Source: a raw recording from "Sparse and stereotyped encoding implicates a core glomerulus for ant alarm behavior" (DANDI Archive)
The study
The authors image odour-evoked calcium responses in the antennal lobe, the brain's first smell centre, of living transgenic clonal raider ants (Ooceraea biroi). They ask how alarm pheromones are represented across glomeruli and how alike this is between individuals. The collection covers alarm pheromones, general odorants and a paraffin oil control.

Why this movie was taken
It is one of many recordings in the unilateral alarm pheromone set, not chosen for what it shows. A worker aged 91-98 days receives 12% 4-methyl-3-heptanol from 2.3 to 7.3 s. GCaMP6s in olfactory sensory neuron axons brightens as calcium rises. Right antennal lobe; up is lateral, right anterior, though the picture may be rotated or mirrored. Left panel: fluorescence, dim planes brightened. Right panel: largest dF/F among planes against the first two volumes, black 0% or less, white +157%; falls are not shown. Two-photon maximum projection of 8 of 33 planes, 15 µm apart (35-140 µm deep), so depths overlap and some are skipped. Sideways shifts were corrected; depth drift and tissue movement can still cause speckle, patches or bright edges. 40 frames, about 1.2 s apart, 0-47.18 s; 0.385 µm per pixel.

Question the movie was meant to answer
Does fluorescence in the antennal lobe change around the odour stimulus, and if so where, when and for how long?

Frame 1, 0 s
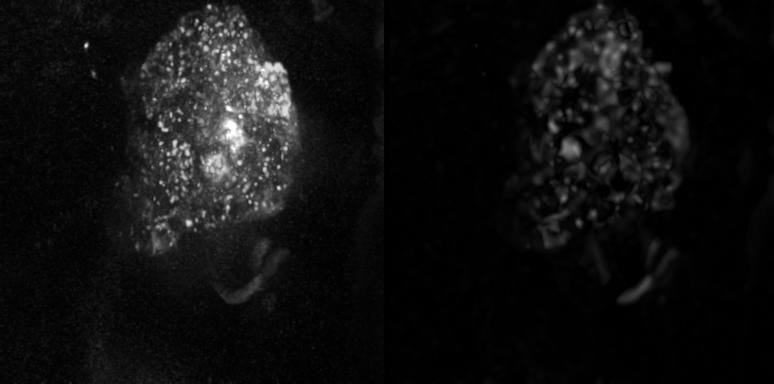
The system is the ant's first smell centre, seen through the axon endings of its olfactory sensory neurons. In insects, neurons sharing an odorant receptor usually converge on the same glomerulus, a knot of synapses where they pass signals to projection neurons and local interneurons. Clonal raider ants have about 500 glomeruli, many more than flies, and only a small fraction usually answer their alarm pheromones (PMC11265976). When an odour opens receptor channels in the antenna, spikes travel to these terminals and calcium enters, driving transmitter release and brightening GCaMP6s. Here 4-methyl-3-heptanol, an alarm pheromone, will test which glomeruli respond: a few dedicated ones or a broad set.

The lobe is now at rest, with the odour still 2.3 s away. Resting GCaMP6s fluorescence outlines a compact neuropil packed with bright spots, plus a few larger bright patches near its centre and along one edge; these reflect sensor content, axon density and resting calcium together, so brightness alone does not mean activity. A mottled dF/F signal, about 16% on average, already covers much of the neuropil, with one compact, glomerulus-sized spot somewhat stronger. Because this volume is itself part of the baseline, such signals show only how the first two volumes differ: spontaneous firing is possible, but tissue movement between the two probably explains much of the patchwork, including the faint curved strand medial to the lobe. Any later rise of this size cannot be credited to the odour by itself.

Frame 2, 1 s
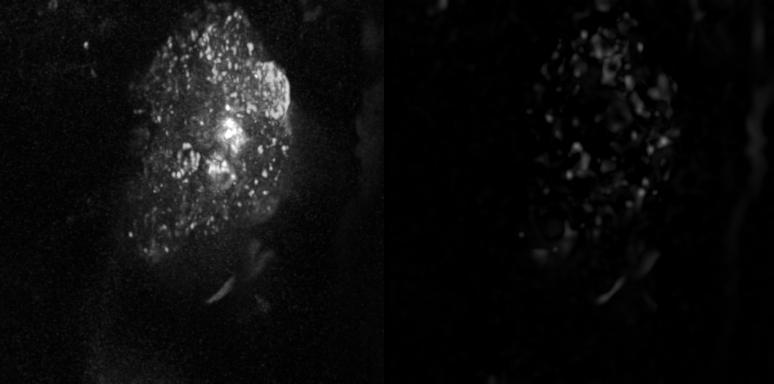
The lobe is still in clean air, 1.1 s before the odour, and its sensory axons show no coordinated calcium rise. The whole neuropil instead seems to move: its outline narrows, the large patch along one edge becomes a sharply bounded lobule, and a ring of bright puncta comes into view beside the central patches. The strand medial to the lobe also changes shape, and a faint band appears beyond the opposite margin. Calcium in the axon terminals would not reshape tissue outside the lobe, so the brain has probably shifted in depth, perhaps pushed by muscles or haemolymph pulses, bringing different parts of glomeruli into the sampled planes.

The compact spot seen at 0 s has given way to an arc beside the new ring, which weakens the case for spontaneous firing there. Both volumes form the baseline, so a rise in one tends to mirror a fall in the other. An odour response will have to exceed this scatter and persist.

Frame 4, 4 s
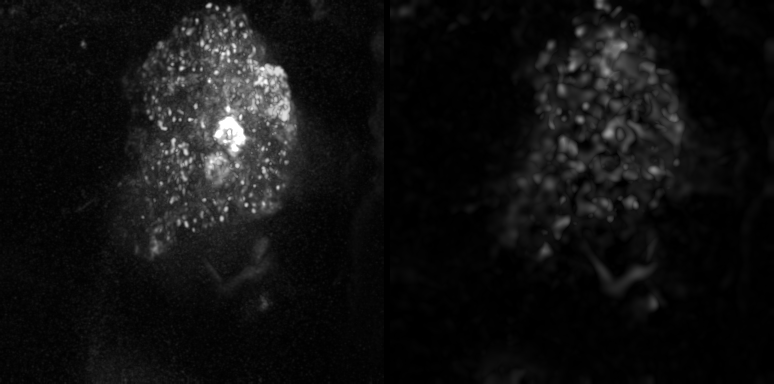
The lobe swings back toward the position it held at 0 s, and a mottled rise returns across the neuropil with it, about 1.3 s into the alarm pheromone. A smooth rise first appears in the lateral part of the lobe at about 2.4 s, only a tenth of a second after the nominal onset, and the mottled signal then spreads, reaching about 22% on average against 16% in clean air at 0 s. Calcium entering many sensory terminals could contribute, but the rise is little larger than that earlier one and no discrete group of glomeruli stands out. It also comes early: in similar recordings from this species, odour responses were typically not yet detected in the first five volumes (PMC11265976).

The larger central patch becomes a bright ring around a dimmer core, making it a candidate responder. Its matching ring-shaped dF/F could equally come from a different depth of the same structure. Movement clearly continues: the edge lobule breaks into separate knobs, and the strand medial to the lobe opens into a V. A site that becomes brighter than it was before at the same tissue position, while its surroundings do not, would favour a real response.

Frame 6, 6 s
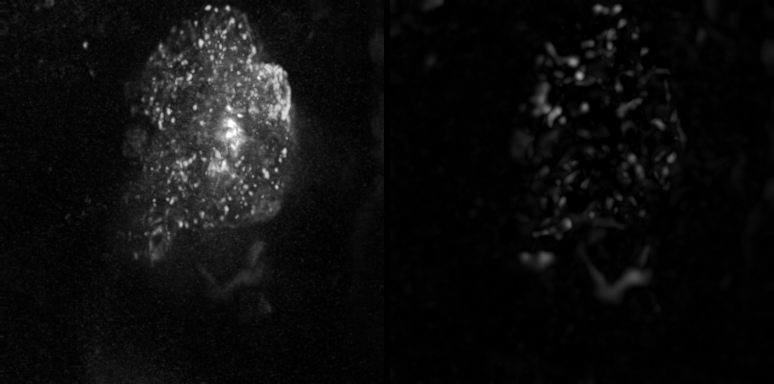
The broad rise across the lobe does not last through the odour. It holds at about 4.8 s, with slightly stronger patches laterally, but by 6 s, with the alarm pheromone still on, only scattered spots remain.

The tissue changes in the same step. The bright central ring shrinks to a smaller, dimmer patch, the knobs of the edge lobule merge back into the sharply bounded form seen at 1 s, and the strand medial to the lobe, a short arc at 4.8 s, returns to a V. Receptor adaptation or presynaptic inhibition could lower terminal calcium during an odour, but GCaMP6s usually dims over a second or more and neither process would reshape the lobule. The brain has more probably shifted in depth again.

This weakens the earlier case for the ring as a responder, and much of the broad rise was probably movement. It does not rule out a response: terminals may have left the sampled planes, and falls are not shown.

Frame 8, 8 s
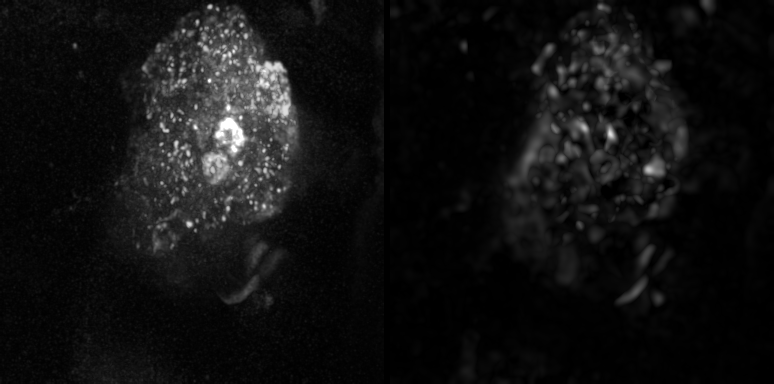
A compact, glomerulus-sized site on the lobule's side of the lobe brightens between 7.3 and 8.5 s, and it is the best candidate so far for a response to the alarm pheromone, which ended about 1.2 s ago. The lobe also swings in this step: the large central ring, partly back at 7.3 s, is sharply open again with a second rounded structure clear beside it, the edge lobule becomes knobbly and the medial strand splits into separate strips. The wider patchy rise, and the smooth band along the margin opposite the lobule, are therefore probably displacement, and dF/F traces edges of both central structures rather than filling them.

The compact site differs. The lobe is back almost where it was at 4.8 s, yet the site is about 20% brighter than then, while the neuropil around it is unchanged, and its dF/F has gone from about 45% to 100%. In another recording of this ant with the same odour, the matching place brightens at about 7 to 8 s with little tissue movement. Rising some 5 to 6 s after the valve opens is slow for receptors and terminals, so odour travel and build-up at the antenna probably add to the delay. Some displacement could still contribute.

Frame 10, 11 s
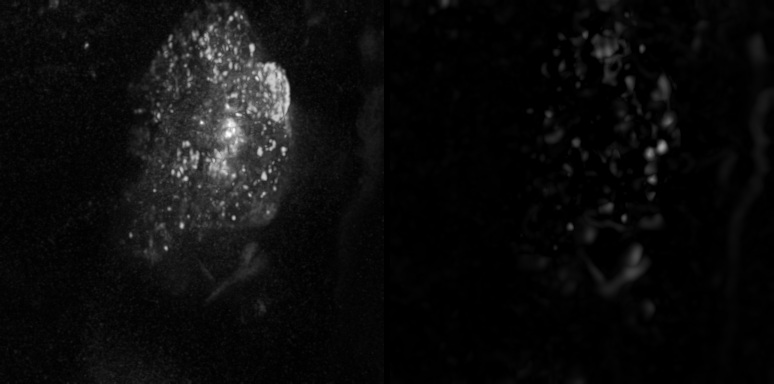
The candidate responder stays bright while the lobe holds still, then disappears from view when the lobe snaps back. At 9.7 s the central ring, its rounded neighbour and the knobbly edge lobule stay in place, the smooth band along the opposite margin is gone, and the compact site on the lobule's side is still about 25% brighter than it was at 4.8 s in nearly the same tissue position. Holding its signal this long after the odour would suit slowly clearing calcium or lingering odour.

By 10.9 s, 3.6 s after the odour, the ring has collapsed to a small patch, the lobule is sharply bounded again and the compact site has given way to a row of small puncta. Its fluorescence falls by nearly half in one volume, to about the level seen at 1.2 s, when the lobe was in a similar position. Calcium clearance would probably fade more gradually and leave the anatomy intact, so the site has more likely left the sampled planes; its loss here does not show that a response ended. Because the 1.2 s volume is in the baseline, returning near it also lowers dF/F everywhere. Similar anatomy at about 1, 6 and 11 s suggests recurring movement, perhaps from muscle or haemolymph pumping, though sampling every 1.2 s could misstate its rhythm.

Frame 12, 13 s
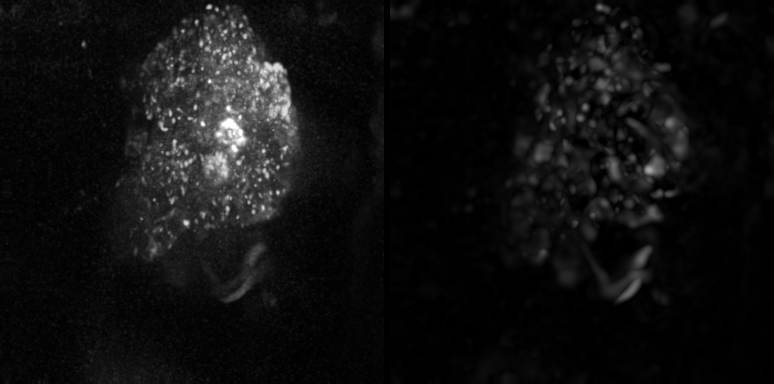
The candidate responder reappears before the lobe has fully swung out, which is hard to explain by displacement alone. At 12.1 s the lobe sits almost exactly where it was at 7.3 s, with the edge lobule still sharply bounded, the central ring beginning to reopen and the medial strand thickening into a curve. Yet the compact site on the lobule's side now shows a dF/F near 80%, against about 30% at 7.3 s, and its fluorescence is up by about a sixth while its surroundings are unchanged. Its sensory terminals probably hold more calcium than before the response window.

A fainter patch has also appeared beside the ring's rounded neighbour, close to a second place that brightens in another recording of this ant with this odour, so it is a weaker second candidate.

By 13.3 s the ring and its neighbour are clear, the lobule is knobbly again, and a mottled rise covers most of the neuropil and reaches the strand outside it. That wide pattern returns in step with the anatomy about 6 s after odour offset, so displacement alone can probably produce it, which weakens the broad rises at 4 and 8 s as odour responses. The compact site is as bright as at 8.5 s.

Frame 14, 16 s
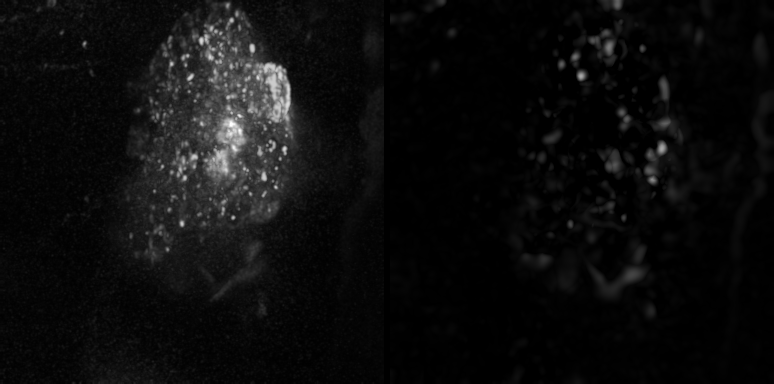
The lobe completes another swing, and most of the raised fluorescence again rises and falls with its position rather than with the odour. At 14.5 s the edge lobule is still knobbly, and a stronger, smooth patch of dF/F appears in the lateral part of the lobe. A smooth lateral rise also appeared at 2.4 s, so its return 7 s after the odour weakens that earlier case for a response at odour onset. The compact candidate on the lobule's side is at its brightest so far in the fluorescence, well above its level in similar positions at 0 and 4.8 s.

By 15.7 s the broad rise has collapsed within one volume: the lobule is sharply bounded, the medial strand thins into a V, and the compact site dims and gives way to a row of puncta, much as at 10.9 s. It is now no brighter than at 7.3 s, when the lobe was in a similar position, so movement clearly masks or mimics part of its signal. The fainter patch beside the ring's neighbour keeps its place. Both central structures stay visible, so the lobe has not returned to exactly the same position. Sharply bounded lobules at about 1, 6, 11 and 16 s support a recurring movement, probably muscular or haemolymph-driven, though slow sampling could disguise a faster rhythm.

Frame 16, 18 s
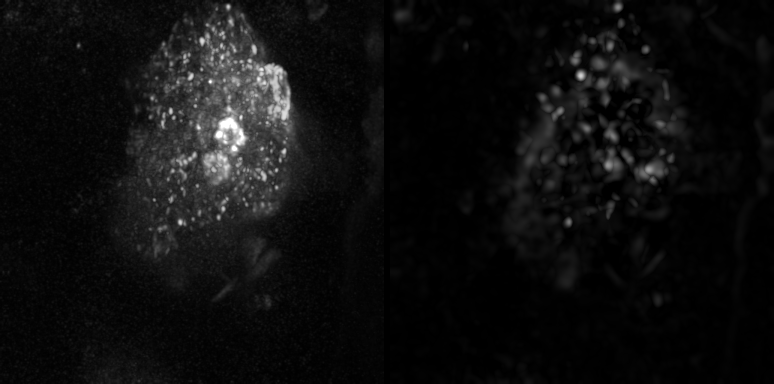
The lobe begins another swing, and the patchy rise returns nearly 11 s after the alarm pheromone ended. At 16.9 s the tissue has moved little: the edge lobule is still sharply bounded and the medial strand begins to separate, while the row of puncta on the lobule's side starts merging into a broader patch at the candidate site. By 18.1 s the central ring is sharply open beside its rounded neighbour, the strand has split into strips, and a smooth band lies along the margin opposite the lobule, much as at 8.5 s.

The candidate site changes shape in steps as the lobe moves, so its visibility depends on which planes cross it. That does not exclude raised calcium there, because it regains signal while the lobule is still sharply bounded, as at 12.1 s. Open rings at about 8.5, 13.3 and 18.1 s strengthen the case for recurring movement. One small lateral punctum also stays raised across this shift, but it was already present at 7.3 s, and its sharp, point-like form suits a displaced bright spot better than a responding glomerulus.

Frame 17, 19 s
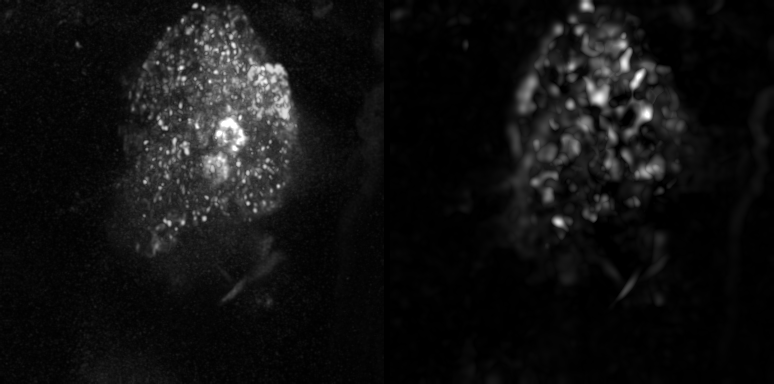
The lobe swings further, and its raised fluorescence becomes stronger and more widespread 12 s after the alarm pheromone ended. Between 18.1 and 19.3 s many glomerulus-sized patches appear across the neuropil at once. The tissue reshapes in the same step: the edge lobule spreads into a wider cluster of knobs, the margin opposite it gains a crisp edge, and the medial strand, outside the lobe, narrows into a V with its own bright dF/F streaks.

Spontaneous or delayed firing could in principle light many terminals together. But the central ring stays open in the fluorescence while its dF/F is a crescent beside a dark gap, as expected if the structure moved relative to the baseline. The lateral punctum noted at 18 s has faded, with other spots appearing nearby, so it no longer stands apart from the movement. The candidate site on the lobule's side remains raised but is no longer the brightest. Motion alone can probably produce changes this large, so a sparse odour response can be recognised only by comparing volumes in which the lobe sits in the same place.

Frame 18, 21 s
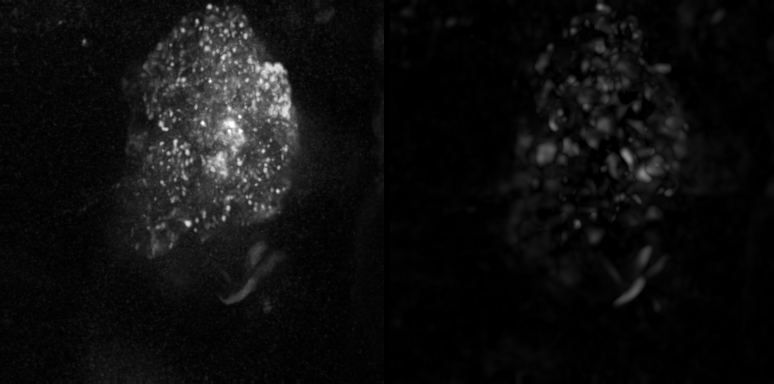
The lobe swings back, and the strong rise at 19 s collapses within one volume, about 13 s after the alarm pheromone ended. The central ring loses its open core and becomes an irregular patch merging toward its rounded neighbour, the edge lobule draws in to a narrower, sharper form, and the neuropil outline tightens on the opposite side.

GCaMP6s can lose much of its signal in 1.2 s, but calcium clearance should leave the same glomeruli dimmer in place. Here the crescent beside the ring and the strongest lateral patches vanish while weaker spots of different shape appear elsewhere, which fits new tissue entering the sampled planes. The lobe now lies very close to where it was at 0 s, although the medial strand keeps its raised streaks, so the match is not complete.

That makes this a useful comparison with clean air. Most of the neuropil is no brighter than at 0 s, but the candidate site on the lobule's side, with an elongated streak beside it, is still some 15 to 25% brighter relative to its surroundings. Raised calcium lasting this long is plausible, and movement explains the site less easily than it explains the surge. This swing falls about 5 s after the one at 16 s, supporting the recurring movement inferred earlier.

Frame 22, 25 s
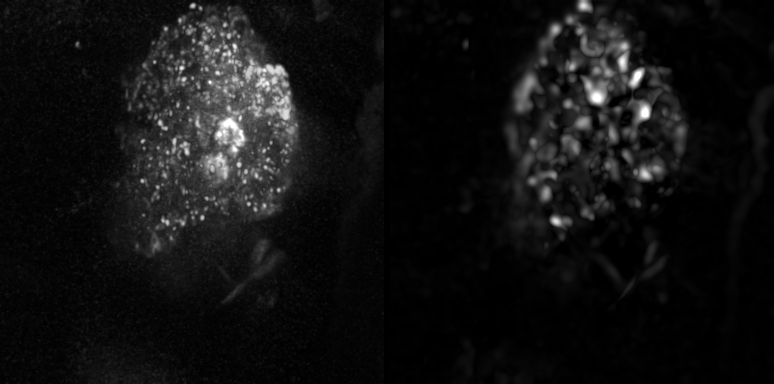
The lobe makes small shifts for about 4 s, then swings abruptly, and many glomerulus-sized patches brighten together about 18 s after the alarm pheromone ended. From 21 to 24 s the central ring reopens and mostly stays in place, while weaker dF/F patterns alternate: a broad rise at 21.8 s gives way to a smooth band along the margin opposite the edge lobule, then to a pattern much like that at 21 s. Such a return is easier to explain by revisited tissue positions than by repeated firing.

At 25 s the strongest patches appear in the lateral half and near the lobule in a single volume. The lobule spreads into more knobs, the medial strand thins and a faint band appears beyond the lobule's margin, much as some of these changes accompanied the 19 s rise. Spontaneous firing could contribute, but movement probably dominates.

The candidate site on the lobule's side and the streak beside it persist throughout, whichever of these weaker patterns surrounds them. The site is still clearly brighter than at 4.8 s when the lobe was similarly placed, as sustained calcium would predict; a lasting local displacement could also hold it up.

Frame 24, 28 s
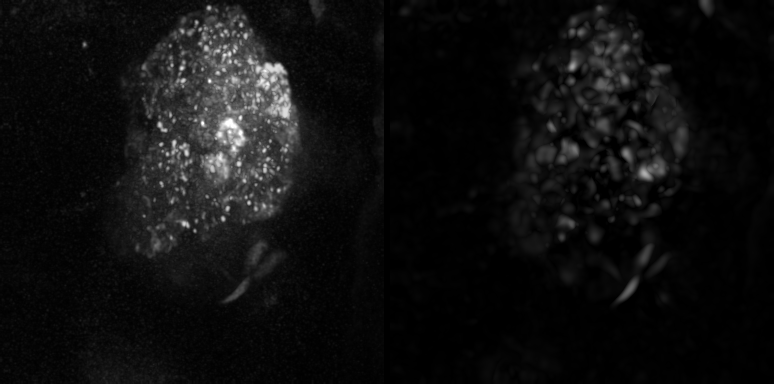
The lobe pauses in its displaced position, then swings back, and the widespread rise ends with that move about 20 s after the alarm pheromone stopped. At 26.6 s the strongest glomerulus-sized patches keep almost the same shapes and positions as at 25 s, while the central ring and edge lobule also stay put. Sustained terminal calcium could look like this, but so could tissue held still at a shifted depth.

By 27.8 s those patches vanish together and weaker ones of different shape replace them. Some structures outside the lobe change in the same step: the faint band beyond the lobule's margin disappears, while part of the medial strand brightens into a sharp streak. Calcium clearing from sensory terminals would not produce these changes, so the brain has probably shifted again.

The candidate site on the lobule's side survives in place. The lobe is once more close to its 0 s position, and the site remains at least 20% brighter relative to its surroundings than it was then, in clean air. That fits calcium still raised after the odour better than a swing that has been undone, although local depth may not match exactly.

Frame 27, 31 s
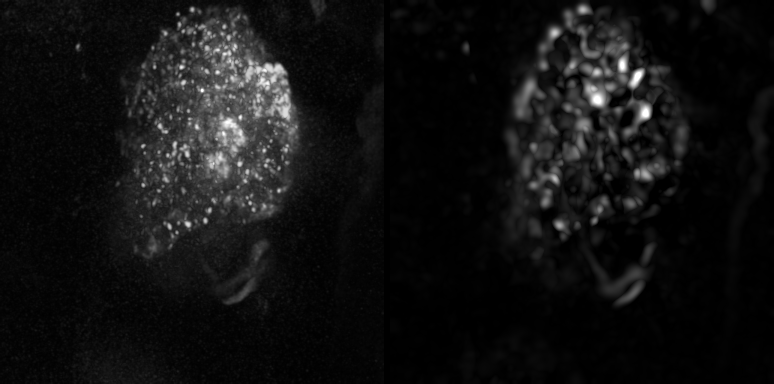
The lobe moves in two steps, and strong dF/F patches return about 24 s after the alarm pheromone ended. From 29 to 30 s the smooth band reappears along the margin opposite the edge lobule, while the central structures stay nearly in place and the medial strand opens from crossed strips toward a V. By 31.5 s the strand's arms join at a thicker base, the lobule widens, the central ring blurs and the faint band returns beyond the lobule's margin.

The strongest patches appear in the lateral half within that one volume, several beside dark gaps, as expected when bright puncta shift relative to their baseline positions. Similar surges at about 19, 25 and 31 s, some 6 s apart, favour recurring movement over a delayed odour response, although rhythmic firing could add to it.

The patch on the lobule's side again keeps its place through the swing, so lasting displacement or sustained calcium remains possible there.

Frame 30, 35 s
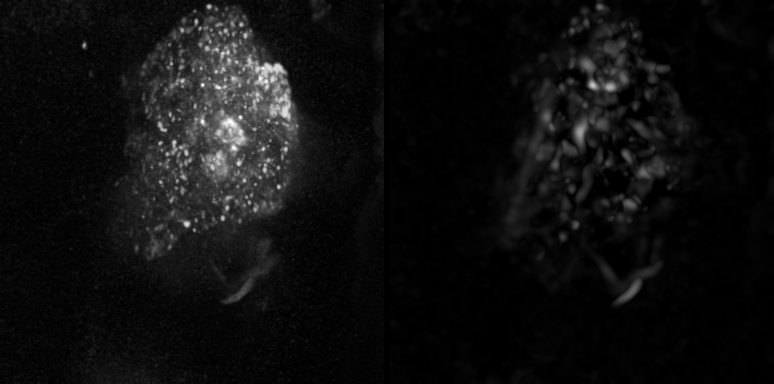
The lobe repeats the sequence of 25 to 28 s: it holds its displaced position for one volume, then swings back, and the strong patches disappear about 26 s after the alarm pheromone ended. At 32.7 s the brightest lateral patches keep their shapes and their adjoining dark gaps, although the central ring sharpens and the medial strand's arms separate.

By 33.9 s those patches are lost together and the faint band beyond the edge lobule's margin vanishes. A smooth oblique band replaces the patches along the opposite margin, where the neuropil outline draws in. Calcium clearing from sensory terminals would not move that margin or remove the band outside the lobe. The central structures barely change during this step, so the displacement is probably uneven across depths.

By 35 s the remaining signal weakens further with little change in anatomy, so falling calcium or a small drift are both possible. The patch on the lobule's side stays in place but dims.

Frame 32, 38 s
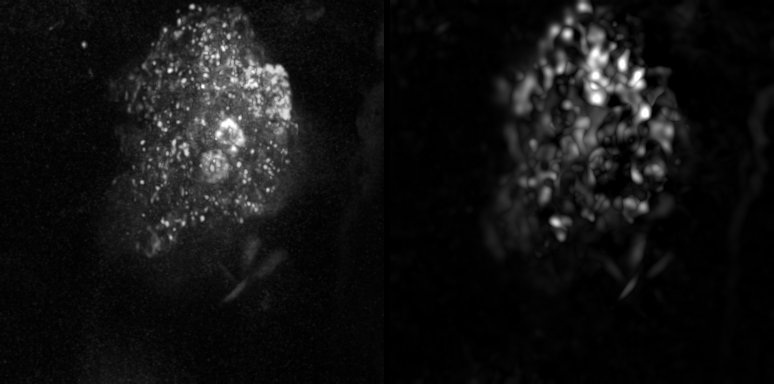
The lobe swings again, and its strongest dF/F signal returns about 30 s after the alarm pheromone ended. The tissue first holds nearly still: at 36 s the central structures and edge lobule barely change, while the smooth oblique band opposite the lobule strengthens slightly. Within the next volume that band breaks up and many glomerulus-sized patches brighten, most strongly in the lateral part of the lobe.

The anatomy changes in the same step. The central ring opens around a dark core, its rounded neighbour becomes distinctly granular, the lobule widens, the medial strand separates into crossing strips and the faint band reappears beyond the lobule's margin. Calcium entering sensory terminals could add to the patches but would not move these outside structures. Surges at about 19, 25, 31 and 38 s, roughly 6 s apart, strengthen the case for recurring movement. The ring was blurred at 31 s but is sharp now, so each swing probably reaches a slightly different position.

A raised patch remains on the lobule's side, but its surroundings have reshaped, making its identity less certain.

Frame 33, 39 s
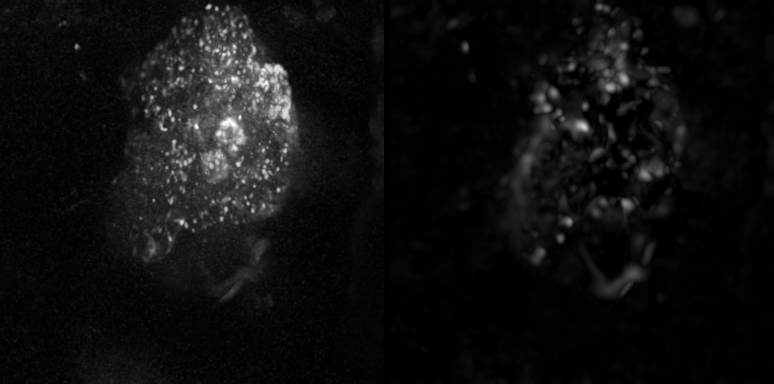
The lobe swings back, and the strong patches of 38 s collapse within one volume, about 31 s after the alarm pheromone ended. Most lateral patches disappear or shrink to weaker spots, while the smooth oblique band returns along the margin opposite the edge lobule, much as at 34 s. The lobule narrows, the medial strand changes from crossing strips to a V, and the faint band beyond the lobule vanishes.

A small isolated spot outside the lobe appears slightly displaced and now has its own dF/F signal. It probably reflects movement, since calcium in sensory terminals would not shift it. The central ring stays open while its neighbour becomes less distinct, so the tissue again seems to move unevenly across depths.

The candidate patch on the lobule's side keeps its paired shape and place but dims a little, so its identity is clearer than I suggested at 38 s. This late, the lobe matches its pre-odour positions less well, so lasting displacement and slowly clearing calcium are hard to tell apart there.

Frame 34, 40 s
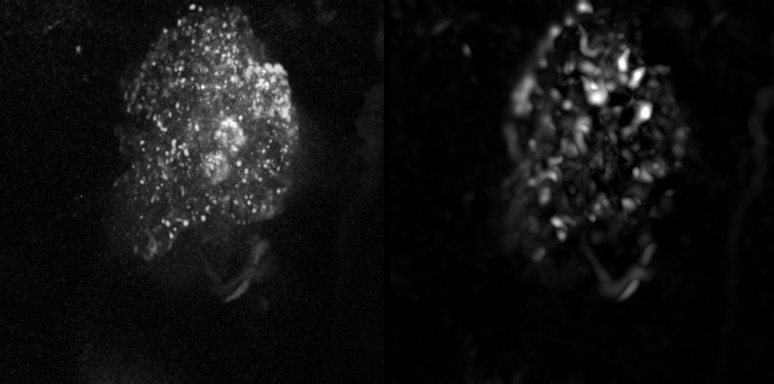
The lobe swings back out only about 2.4 s after the surge at 38 s, and many glomerulus-sized patches brighten within one volume, nearly 33 s after the alarm pheromone ended. The strongest lie in the lateral half beside sharp dark gaps, as expected when bright puncta move off their baseline positions. The smooth oblique band breaks up, and a stronger rim appears farther laterally, where the neuropil margin has moved outward.

The lobule widens and the faint band beyond it returns, as in earlier surges. The central ring dims and loses its open core while its neighbour becomes more distinct, so this position differs from that at 38 s. Firing could add to the patches but would not move the margin or the outside band. The short interval means the roughly 6 s rhythm I inferred is less regular than I suggested.

The paired patch on the lobule's side again stays in place, slightly reshaped, so it remains unexplained by the swing alone.

